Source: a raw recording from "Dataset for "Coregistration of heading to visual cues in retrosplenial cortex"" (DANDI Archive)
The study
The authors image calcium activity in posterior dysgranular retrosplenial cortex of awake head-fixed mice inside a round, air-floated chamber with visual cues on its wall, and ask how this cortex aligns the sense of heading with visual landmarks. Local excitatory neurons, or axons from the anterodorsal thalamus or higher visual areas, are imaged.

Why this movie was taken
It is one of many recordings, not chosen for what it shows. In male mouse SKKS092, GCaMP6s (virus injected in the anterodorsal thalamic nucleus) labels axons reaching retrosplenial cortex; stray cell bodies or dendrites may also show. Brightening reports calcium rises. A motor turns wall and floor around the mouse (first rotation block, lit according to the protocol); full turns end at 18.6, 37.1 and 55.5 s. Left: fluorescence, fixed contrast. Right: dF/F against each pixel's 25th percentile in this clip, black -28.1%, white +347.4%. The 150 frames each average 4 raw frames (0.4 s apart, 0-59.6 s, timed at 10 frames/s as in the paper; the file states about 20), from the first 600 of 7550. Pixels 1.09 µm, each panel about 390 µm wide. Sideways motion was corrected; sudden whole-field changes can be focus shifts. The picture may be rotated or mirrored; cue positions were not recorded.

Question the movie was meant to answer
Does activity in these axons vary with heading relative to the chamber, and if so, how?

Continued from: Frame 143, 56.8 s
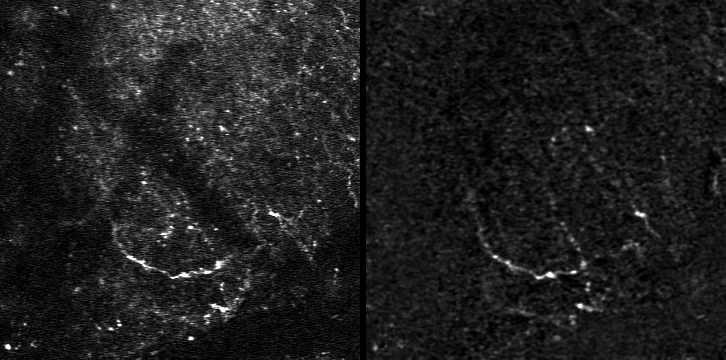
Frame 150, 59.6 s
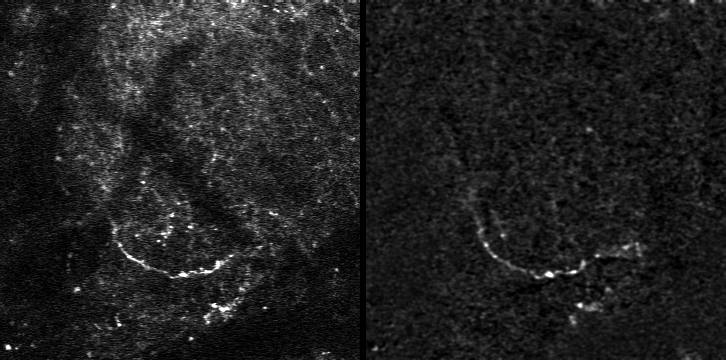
The curved axon probably goes on spiking to the end of the clip, its arc still raised at 59.6 s, near 80° of the fourth turn at steady speed. Over 13 s of activity, about 260° of rotation, makes sharp heading tuning unlikely. A bouton cluster below it also stays bright. The bouton near the vessel's lower end instead dims stepwise from 57.2 s to well below half by 59.2-59.6 s, as expected once firing stops and calcium is cleared.

The looped fibre is bright at 57.2-58.8 s, held up longer than in its earlier bursts, and continues past the arc to the bouton cluster below, so it is probably a separate axon crossing there. It loses about half its signal along its path by 59.2 s while its brightest bouton falls less, so clearance after a last burst is likely, with some focus change possible. Fibres seen briefly at 57.2 s may reflect focus too.

The winding axon, due near 59 s, misses a second time, so heading alone is unlikely to drive it. Over three turns, the lower-vessel bouton comes nearest to repeating, once per turn near 140-250°, with a second episode around 0° on two of three occasions; the other axons follow no consistent angle.

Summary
Axons from the anterodorsal thalamus carry spikes into retrosplenial cortex, where calcium entering their boutons brightens GCaMP6s. In other work, many of these cells fire near one preferred heading. Here, small and changing sets of fibres are active while most neuropil stays near baseline.

Different axons hand activity on every few seconds, rising within one or two frames and halving about every second as calcium is cleared. The straight axon is raised at 0.0 s and bursts near 5, 30.4, 34.4 and 38 s, and the compact body at the field's edge brightens with it. The winding axon, which I also followed as the branched one, is active at 7.6-8.0, 16.0-17.2, 18-20 and 21.2-23.2 s and then not again. The crossing, far-side and diagonal fibres are one axon, seen mainly at 2.0, 6.8, 12.0, 17.2, 20.0, 26.4-28.0 and 29.6 s. The curved axon is active at 17.2-21.2 s, from 25.2 to about 36 s and from 46.0 s to the end. Brain movement or focus probably distorts the signals at 0.4, 15.2 and 16.8-17.2 s, while the recruitment at 34.0 s looks more like many fibres firing together.

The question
Activity varies during rotation, but this minute does not show a consistent relation to chamber heading. Angles here count from the start of the clip; the recorded heading is 51° higher. None of the fibres followed repeats across the three turns better than chance. The same comparison usually finds an artificial axon locked to heading within about 15°, but usually misses one that wanders by 45°, so sharp, stable tuning is unlikely for these fibres if they stayed in focus, while broad or drifting tuning remains possible.

The lower-vessel bouton comes nearest. It is raised once per turn near 195-255°, 185-240° and 135-220° (10.0-13.2, 28.0-30.8 and 44.0-48.4 s). A second episode spans the end of the first turn (15.6-22.8 s) and of the third (55.2-58.4 s), but is absent at the end of the second, so two favoured headings are only a suggestion. The straight axon peaks near 100°, 230°, 310° and 15°, and the winding and diagonal axons appear at many angles. Three turns and a shifting plane limit the answer.

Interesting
1. The straight axon and compact body repeatedly brighten together, regardless of angle (0.0, 5.2, 30.4, 34.4 and 38.0 s). Before two of these bursts the same wider group of fibres came up one step earlier (4.4 and 34.0 s). They could be one stray neuron, or separate cells sharing an arousal or movement drive; a recurring focal plane is less likely, since steady boutons did not change. The coupling is fairly secure but its cause is not. A z-stack tracing the processes, with pupil and running records, would test this.

2. The lower-vessel bouton can outlast its axon's signal (46.8-48.0 and 56.8 s) and has one or two episodes per turn. Two overlapping axons, similar-looking cues or two-direction firing, known from some retrosplenial cells in rats (PMC6055052), could explain this; confidence is low. Many more turns, cue removal and imaging at several depths would separate these.

3. The curved axon stays raised for over 13 s (46.0-59.6 s), while the looped axon that crosses it fires separate bursts (45.2, 51.6, 54.0 and 57.2 s) that each clear within seconds. Sustained spiking therefore seems likelier than unusually slow clearance, perhaps from broad tuning, a drifting heading signal or a behavioural state. Stopping the chamber at set angles, in light and darkness, would help distinguish them.

